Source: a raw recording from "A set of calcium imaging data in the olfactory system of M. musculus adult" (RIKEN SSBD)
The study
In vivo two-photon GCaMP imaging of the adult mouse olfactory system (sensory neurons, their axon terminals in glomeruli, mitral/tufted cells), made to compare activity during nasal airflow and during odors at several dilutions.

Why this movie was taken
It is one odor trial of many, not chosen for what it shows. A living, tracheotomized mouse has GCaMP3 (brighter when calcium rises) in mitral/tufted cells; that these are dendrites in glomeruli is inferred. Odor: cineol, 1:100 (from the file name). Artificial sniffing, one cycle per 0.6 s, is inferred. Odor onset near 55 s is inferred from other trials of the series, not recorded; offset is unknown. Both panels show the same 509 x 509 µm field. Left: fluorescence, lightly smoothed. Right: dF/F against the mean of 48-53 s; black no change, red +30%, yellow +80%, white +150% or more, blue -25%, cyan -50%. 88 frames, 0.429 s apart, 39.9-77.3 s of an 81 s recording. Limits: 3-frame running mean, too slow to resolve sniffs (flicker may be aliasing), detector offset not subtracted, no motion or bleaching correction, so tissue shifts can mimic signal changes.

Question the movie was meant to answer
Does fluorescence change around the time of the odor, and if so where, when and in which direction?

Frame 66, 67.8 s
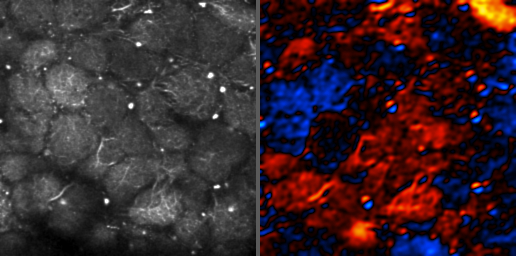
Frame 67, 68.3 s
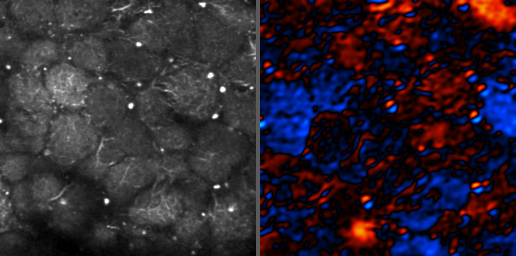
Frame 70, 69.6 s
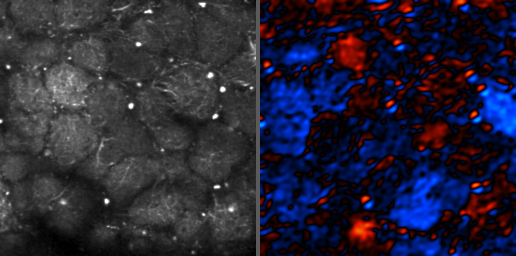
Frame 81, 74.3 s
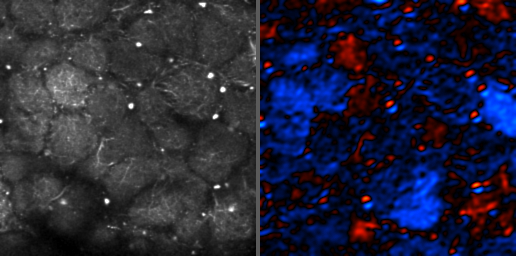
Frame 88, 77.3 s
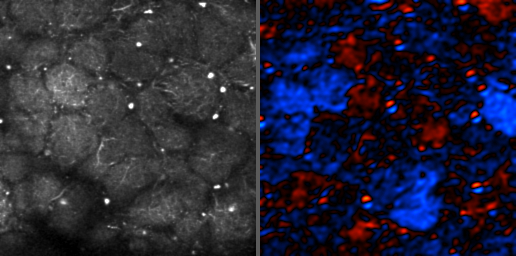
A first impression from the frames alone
Two excited glomeruli fall 20-25% below reference after odor and stay there, with their pre-odor rhythm reduced. Frames: both go from strong excitation to uniform dimming that fills their outlines and lasts nine seconds to the end of the movie. From the notes: the 1.5 s ripple shrinks to less than half, and the effect recurs in two repeat trials. Established: afterhyperpolarization and most phasic GABA effects usually end sooner, and sensory neurons adapt. Inference: odor leaves the receptor neurons of these glomeruli less responsive to airflow, removing a tonic drive that was part of the baseline. A smaller ripple with a lower mean fits lost drive better than a focus shift. Presynaptic inhibition or a local haemodynamic change could look similar.

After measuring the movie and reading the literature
Two odor-excited glomeruli end dimmer, less sniff-locked
In one mouse's olfactory bulb, two spots excited by an odor became 18 to 36 percent dimmer than before once it ended, and their pulsing with each artificial sniff fell by 54 to 99 percent for the remaining nine seconds, in 3 of 3 trials; the cause is untested.

The cause cannot be settled here. Imaging of sensory terminals, blank trials, airflow-off periods and GABA blockers are all missing. The one indirect test available, whether the undershoot goes with sniff-locking rather than with brightness, came out against the favoured reading.

What is seen is solid but narrow: two glomeruli, one field, one odor, three repeat trials. Both are strongly excited by cineol. Within about 2 s of its end the edge glomerulus is 35-36% below its pre-odor level and the coarse-dendrite glomerulus 18-28% below, in 3 of 3 trials, with little recovery by the last frame. Removing a pre-odor linear trend leaves -32 to -38% and -16 to -26%; leaving out registration changes nothing.

The slow ripple is the 0.60 s artificial sniff seen through slow sampling: its frequency unfolds to that period and its phase slides down the image as line scanning predicts. After odor it falls 78-99% in the edge and 54-66% in the coarse glomerulus, beyond the fall in mean, at unchanged sniff frequency. Running averaging and aliasing scale all ripples alike and cannot create the step.

Several measurements limit the reading. Ripple declines in all seven sniff-locked glomeruli, 21 of 21 glomerulus-trials, including three glomeruli the odor did not excite, so a shared component such as slightly weaker airflow is likely. Edge stands out in every trial; coarse in two of three. A fourth excited, sniff-locked glomerulus hardly dips. A third apparent dipper shrinks to 5% in one trial after trend correction. Across twelve excited glomeruli, dip depth follows ripple and resting brightness equally; the two are nearly the same variable (0.91), and ripple adds nothing once brightness is held constant (-0.10). Any mechanism that silences active glomeruli would look like this.

My commitment: in these two glomeruli sniff-locked signal really is reduced after odor (0.93). Adaptation of their sensory neurons is the simplest single cause (0.4), with presynaptic or glomerular inhibition close behind (0.3) and changed airflow or residual odor next (0.15).

The nearest paper I opened shows that prolonged odor weakens later glomerular odor responses for minutes through peripheral adaptation. Another shows that airflow contributes to resting glomerular activity. What may be left as new is a lasting post-odor loss of resting and sniff-locked signal without odor. The likely source paper, about airflow sensitivity, could not be read and may already show it.

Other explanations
1. Presynaptic (GABA-B, dopamine) or glomerular inhibition. For: lowers mean and ripple alike, and brighter, more active glomeruli have more to lose, which fits the brightness relation. Against: little recovery in 9 s. Not separable here. About 0.3.

2. Changed airflow after the odor valve, or residual odorant. For: ripple falls in 21 of 21 glomerulus-trials, including glomeruli the odor did not excite, so a shared component is likely. Against as the whole cause: edge loses 78-99% while bright left loses 10-38%; trend-corrected, unexcited glomeruli barely dip (+7 to -6%); sniff frequency is unchanged. About 0.15 as main cause.

3. Afterhyperpolarization of mitral/tufted cells. For: follows excitation, and brightness could decide who has activity to lose. Against: 9 s is long (established knowledge). The strongest responder (+222%) shows no undershoot, but its low resting signal could hide one. About 0.1.

4. Blood volume or vessel change. Against: confined to glomerular outlines, within about 2 s of odor end; ripple falls more than mean. About 0.03.

5. Focus, motion or bleaching. Against: dip unchanged without registration, puncta change 4-9%, edge depth repeats within 1-2 points; resting edge brightness the same in each trial. About 0.02.

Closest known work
Nearest opened: PMC4585128 (passages). After 30 s of odor, GCaMP2 glomerular responses to that odor are 70% of normal at 1 min and recover by 6 min, while nerve-shock responses are not reduced, so adaptation is peripheral. Same: odor weakens a glomerulus's later drive. Left as new: a fall in resting level and in sniff-locked signal without odor, in 2 glomeruli.

PMC13116878 (passages): nostril plugging lowers basal glomerular calcium, so airflow contributes to baseline. Differs: no fast post-odor fall in odor-activated glomeruli in the passages read.

PMC8059884 (passages): suppressed mitral/tufted signals often come with glutamate below baseline, possibly from sensory adaptation. Differs: suppression scored only to 500 ms after odor.

PMC6597857 (passages): artificial inhalation; suppression visible only when ongoing activity is high, which matches the brightness relation here. No long post-odor loss in passages read.

PMC7378796, PMC8369031, PMC3610170: passages opened; nothing on odor removing airflow drive. PMC5719977, PMC4219419: word searches with no hits.

Not open: PMC3761593, PMC4299258 on receptor mechanosensitivity.

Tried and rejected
My first draft said dip depth follows pre-odor sniff-locking; withdrawn, because it disappears once resting brightness is held constant. It also counted three glomeruli; the third weakens to -5% in one trial after trend correction, so the claim is narrowed to two. It called ripple loss selective; narrowed, because 21 of 21 glomerulus-trials lose some. Dips of 7-19% in the unexcited left glomeruli: mostly a slow pre-existing decline (trend-corrected +7 to -6%).

Rejected as main causes: focus, motion, bleaching, saturation; noise; changed sniff frequency; mere scaling of ripple with mean.

Processing: the 3-frame mean attenuates the ripple about fivefold at this frequency (calculated), equally before and after and in every glomerulus, so amplitudes are underestimates and ratios stand. Aliasing turns 0.6 s into 1.5 s but cannot make a step in the mean. Line-scan phase within one ROI is small. Smoothing cannot create a dip confined to one glomerulus. A changed waveform with less fundamental and more second harmonic is not supported: the 1.0 Hz alias also falls in edge and coarse in 6 of 6. The 40-77 s excerpt hides recovery and any earlier trend, and the undocumented detector offset makes percentages lower bounds if positive. ROIs were drawn by hand. The first registration script crashed and was rerun.

